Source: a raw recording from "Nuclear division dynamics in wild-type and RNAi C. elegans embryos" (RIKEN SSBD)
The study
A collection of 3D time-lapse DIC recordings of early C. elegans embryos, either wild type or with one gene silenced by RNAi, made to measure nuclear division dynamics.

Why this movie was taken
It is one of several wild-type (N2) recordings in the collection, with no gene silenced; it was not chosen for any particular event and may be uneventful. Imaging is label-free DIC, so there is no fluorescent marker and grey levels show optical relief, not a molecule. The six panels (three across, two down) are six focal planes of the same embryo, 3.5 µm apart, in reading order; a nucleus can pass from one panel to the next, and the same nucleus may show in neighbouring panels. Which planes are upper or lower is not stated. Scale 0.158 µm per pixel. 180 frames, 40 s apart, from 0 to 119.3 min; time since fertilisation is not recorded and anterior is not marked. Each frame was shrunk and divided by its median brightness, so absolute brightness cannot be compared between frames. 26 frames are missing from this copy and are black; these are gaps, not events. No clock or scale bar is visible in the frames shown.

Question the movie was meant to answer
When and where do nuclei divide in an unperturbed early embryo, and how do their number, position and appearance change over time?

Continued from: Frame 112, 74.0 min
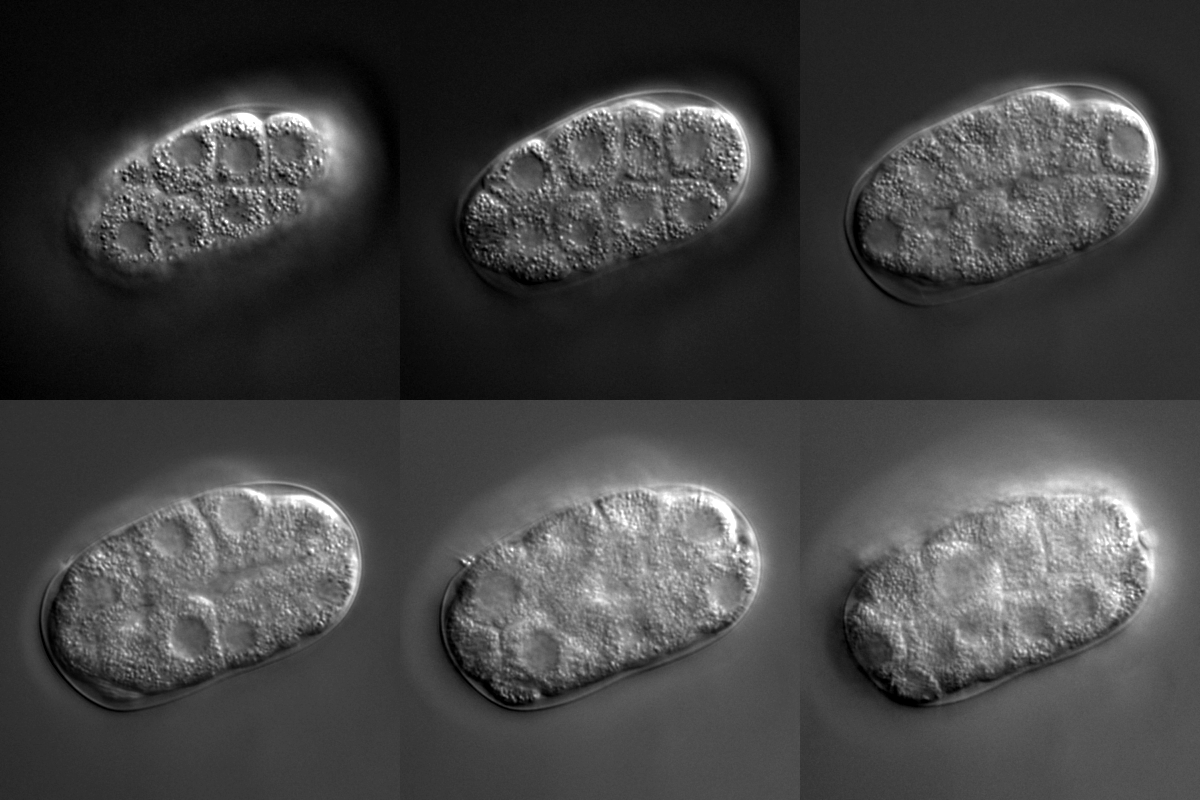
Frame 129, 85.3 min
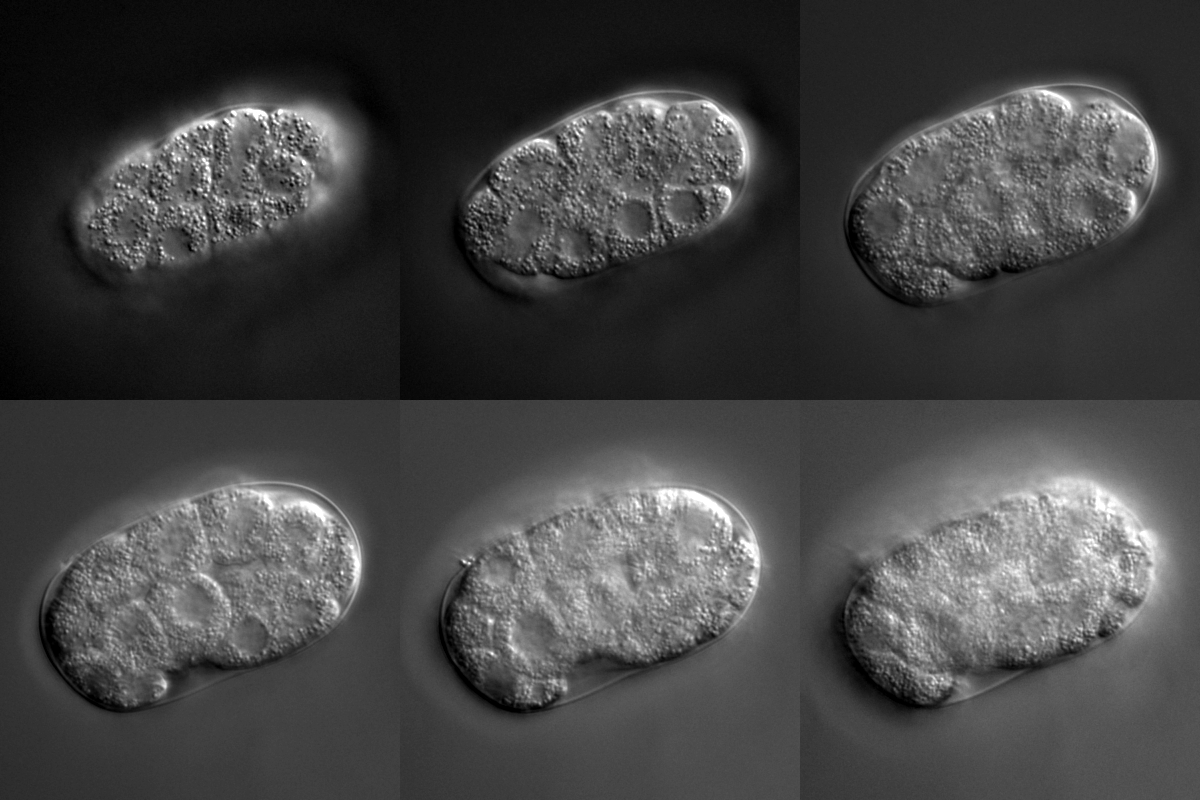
Gastrulation is now visible: the probable E daughters are sinking inward from the ventral surface. A small gap beside the posterior–ventral cells at 80.0 min becomes a broad hollow through the third to sixth planes by 83.3–85.3. Probable Ea's large, outlined nucleus moves deeper in the fourth plane, and probable Ep's, just behind it in the fifth, does the same; each shifts about 2–4 µm inward from 80 to 85 min. This supports the earlier suspicion of ingression. In other work, apical actomyosin coupled to cadherin junctions shrinks the exposed surface while neighbours close over it (PMC10081768); here the hollow is still open, with a small cell, probably P4, bulging at its posterior edge.

Both E nuclei have stayed intact for over 30 min since E divided, fitting the known extended Ea/Ep cycle, about 42 min in wild type. In wee-1.1 mutants that cycle is shorter yet gastrulation proceeds (PMC4152275), so its full length is not strictly required.

Dorsal AB nuclei, outlined at 81.3, are mostly indistinct by 85.3, suggesting mitotic entry about 24 min after the last round, a clear slowing. Probable MS granddaughters keep crisp nuclei. A posterior–dorsal cell, probably a C daughter, loses its large nucleus at 77–79 min, and a smaller one is crisp nearby in the sixth plane by 80.0, so the C lineage has probably divided again. I cannot confirm AB furrows.

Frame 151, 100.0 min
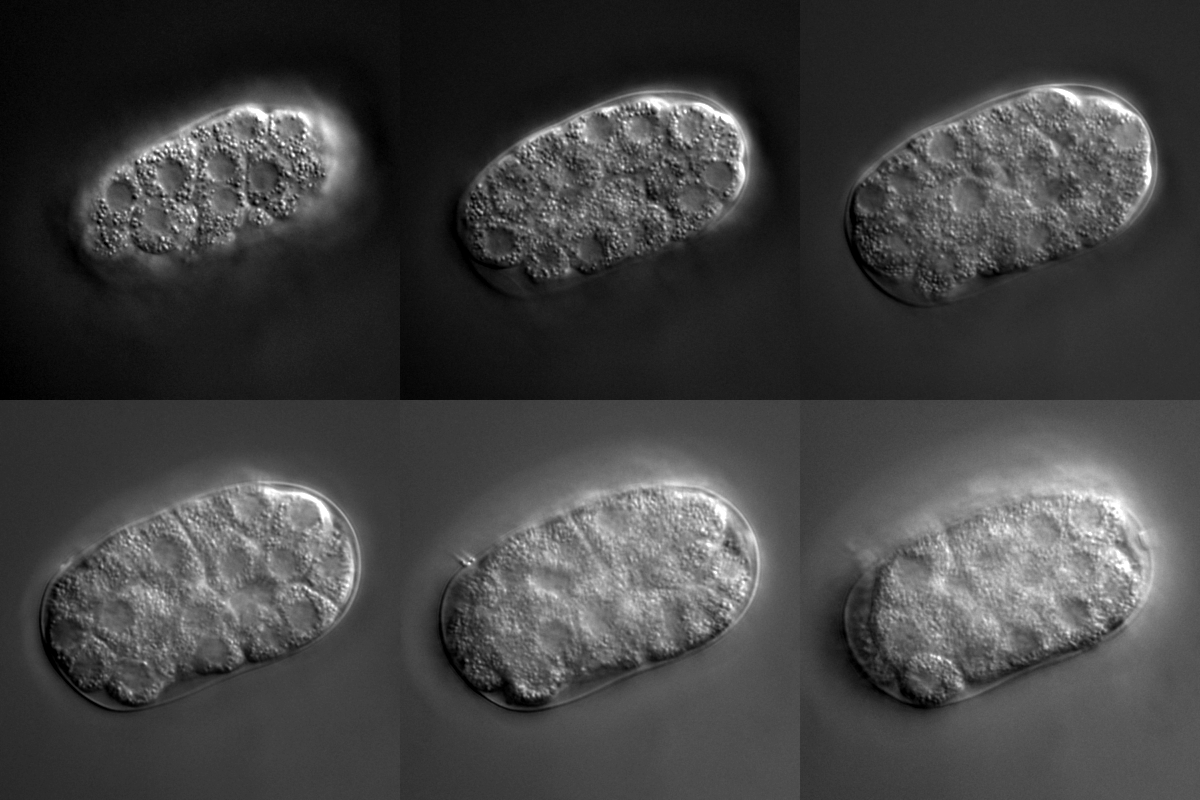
The probable E daughters have divided inside the embryo and ventral cells have then closed over them, while the AB and later the MS lineages completed another mitosis. Ea's nuclear outline is lost between 86.0 and 87.3 min and Ep's by 89.3, about 36–37 min after E's own breakdown and 17–18 min after the MS daughters', against about 19 min in other wild-type embryos (PMC4152275). Smaller nuclei then appear at that depth in the third to fifth planes by 90–92, probably the four E granddaughters.

The ventral hollow stays open through 94.6 min, then shrinks to about half by 96–97; by 100.0 nucleated cells line the former opening and a shallow notch remains. Apical constriction probably drew E inward, while the final closure coincides with division of the ventral MS cells.

AB nuclei re-form by 90.0 and enlarge thereafter, now smaller and more numerous along the dorsal and anterior sides. This supports the suspected mitosis and about 32 AB cells.

Probable MS granddaughters keep large nuclei through 92.6, lose them by 95.3–97.3, and are followed by several smaller ventral nuclei at 100.0, suggesting eight MS descendants. Their cycle is about 25 min, against 20 before. Of two posterior–ventral cells, one, probably D, loses its nucleus by 98.6 and is probably dividing; the other, a protruding cell that is probably P4, keeps its own. The embryo probably has about 50 cells, though deeper ones cannot be counted.

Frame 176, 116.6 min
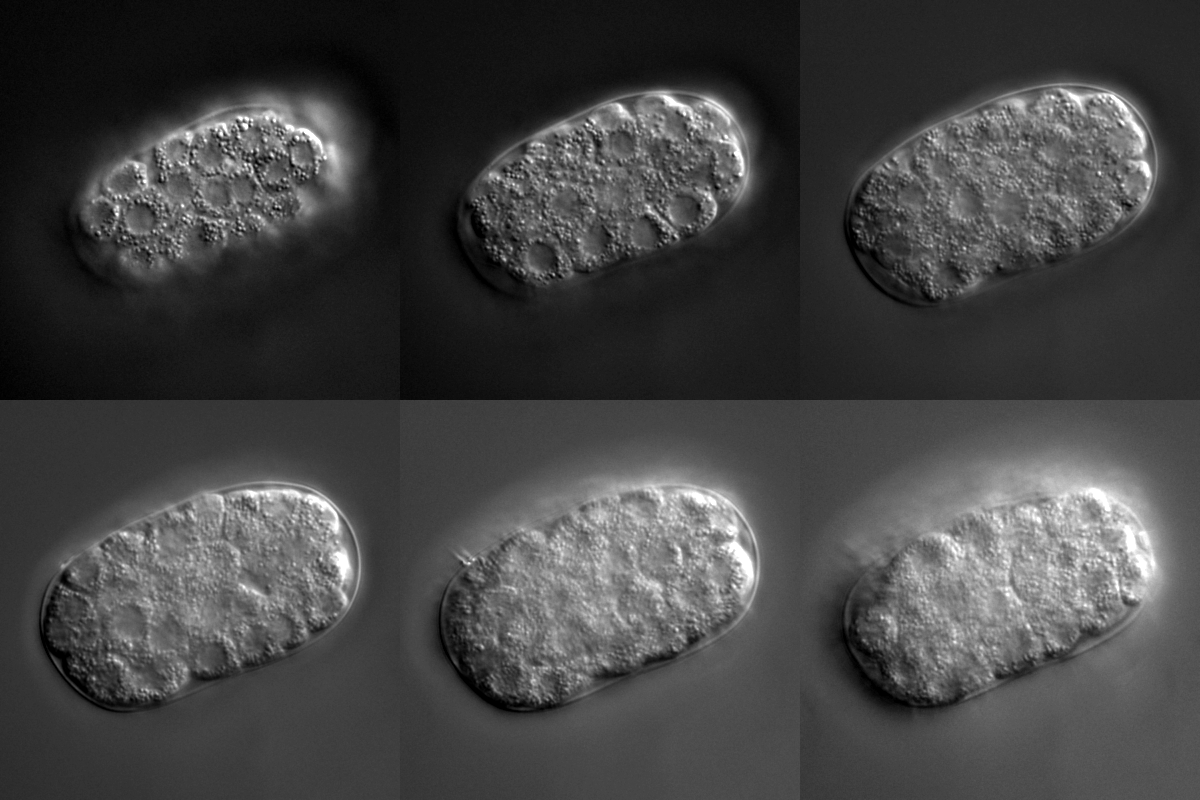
The AB lineage has completed another mitosis, probably taking it from about 32 to 64 cells and the embryo to roughly 80–90, though I cannot count the deeper ones. Many dorsal and anterior nuclei, about 4–5 µm across, stay outlined to 110–111 min, lose their outlines between 111.3 and 114.0, and smaller ones line these surfaces by 116.6. Clefts deepen at the anterior pole by 114.0 min, as rounding or dividing cells would produce, then partly flatten by 116.6. The AB cycle is about 26 min, slightly longer than the last.

A posterior–dorsal cell, AB- or C-derived, follows the same course earlier in the sixth plane: a crisp nucleus at 105.3 min, an elongated clear zone at 108.0, and a small nucleus at 114.0.

Probable MS descendants have instead enlarged their nuclei along the ventral side of the second plane, so they remain in interphase.

The rounded posterior–ventral cell, probably P4, stops protruding by about 108 min, and the last of the ventral notch flattens by about 112. In other work P4 ingresses after E, which may explain this, but division or a depth shift is possible. A large internal nucleus in the third plane, probably an E granddaughter's, stays outlined, so that lineage has not visibly divided again.

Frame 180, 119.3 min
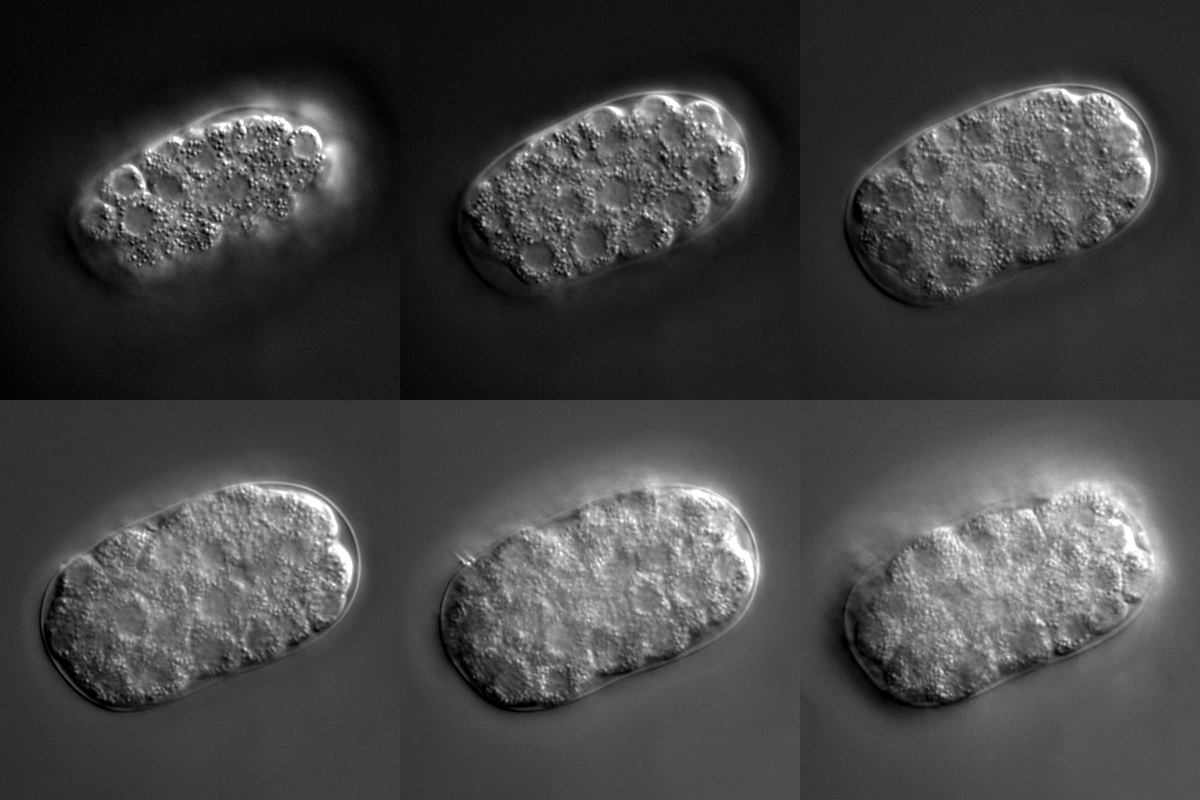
The AB lineage has returned to interphase, and the recording ends with probable MS descendants still waiting to divide. Dorsal and anterior nuclei, presumably AB, become rounder and more distinct in the first two planes by 119.3 min, fitting post-mitotic nuclear growth and supporting the last AB round. A central nucleus also sharpens in the second plane from 118.0 min, through growth or movement into focus.

Four ventral nuclei in the second plane, probably MS descendants, stay outlined throughout, about 23 min after that lineage's last envelope breakdown. Their cycle is therefore nearly as long as the previous one without visible mitotic entry.

Internal nuclei in the third and fourth planes, probably in E granddaughters, also stay outlined, about 30 min after that lineage's last division, so E remains among the slow lineages. P4 cannot be identified securely, so its timing is left open.

Several internal cell boundaries in the fourth and sixth planes soften, consistent with rounded cells relaxing and packing together, while a new dorsal cleft in the sixth could mark a late division or a cell shifting in depth. Over two hours, the embryo has gone from one cell to probably 80–90, with lineages progressively out of step.

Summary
The embryo cleaves a fixed volume inside its shell, using cortical polarity and spindle positioning to produce lineages with different clocks. The zygote entered mitosis by about 1.3 min and divided by 5.3 min into larger AB and smaller P1. AB furrowed at 17–18 min, P1 about 1.3 min later, giving the four-cell diamond at 20 min. ABa and ABp skewed at 30.7 min, offsetting left and right daughters; EMS divided by 34 min and P2 by 37 min, giving eight cells. AB descendants then divided in near-synchronous waves, with envelope breakdown near 42–43, 59–60, 85 and 111 min, while MS followed at about 48.5, 69 and 94–97 min. P3 probably divided at 60–62 min. In other work PAR-dependent mitotic regulators and checkpoint control help set such differences (PMC7859328). Between mitoses, nuclei re-formed, swelled and moved, and rounded cells flattened together. Probable E daughters sank inward at 80–85 min and divided inside at 87–89 min; the hollow over them mostly closed at 95–97 min, as ventral MS cells divided. The embryo ended with probably 80–90 cells.

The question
The movie answers this partly: clearly to about eight cells, less so later. Nuclei cycle from small and re-forming, to large and outlined (24.7, 40.7 min), to diffuse clear zones at mitosis. AB breakdown intervals lengthen from about 14 min to 17, 24 and 26 min; MS lags AB, and E lags MS (breakdown near 50 and 87 min, about 37 min apart). Division site and axis vary by cell: off-centre in the zygote, through the depth in ABa and ABp, lengthwise in EMS and MS. Nuclei become smaller and more numerous (62.0, 119.3 min). Later cell identities, P4's fate, many deep nuclei and the final count remain uncertain; six planes and missing frames limit tracking.

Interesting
1. AB cycles lengthen most sharply, from about 17 to 24 min, at the sixteen-AB-cell stage. Falling cell volume, dilution of maternal factors or new transcription of inhibitors could cause this; in other work cycle length scales with cell volume (PMC4309120), and loss of wee-1.1 shortens this AB cycle slightly (PMC4152275). I am fairly sure of the slowing, not the cause. Histone and PCNA reporters would show which phase lengthens; altering embryo size would test volume.

2. Probable E nuclei stay intact for about 35 min, move inward, then divide before the hollow closes. Ingression may be easier before mitosis, but wee-1.1 mutants with a shorter Ea/Ep cycle still gastrulate (PMC4152275), so the full delay is not required. I am moderately sure: E's identity is inferred, though its division follows the MS daughters' by the expected interval. An E-lineage reporter with labelled myosin, plus still earlier forced mitosis, would test it.

3. Nuclei shrink as cells do: before mitosis they measure about 9 µm in ABp, 6–7 at eight AB cells, 5–6 at sixteen and 4–5 at thirty-two. Limited import or membrane supply could scale them; in other work nuclear volume follows cell volume (PMC4309120). The trend is clear, but fixed planes confound exact size. A nuclear-envelope marker, 3D volumes and altered import would test it.

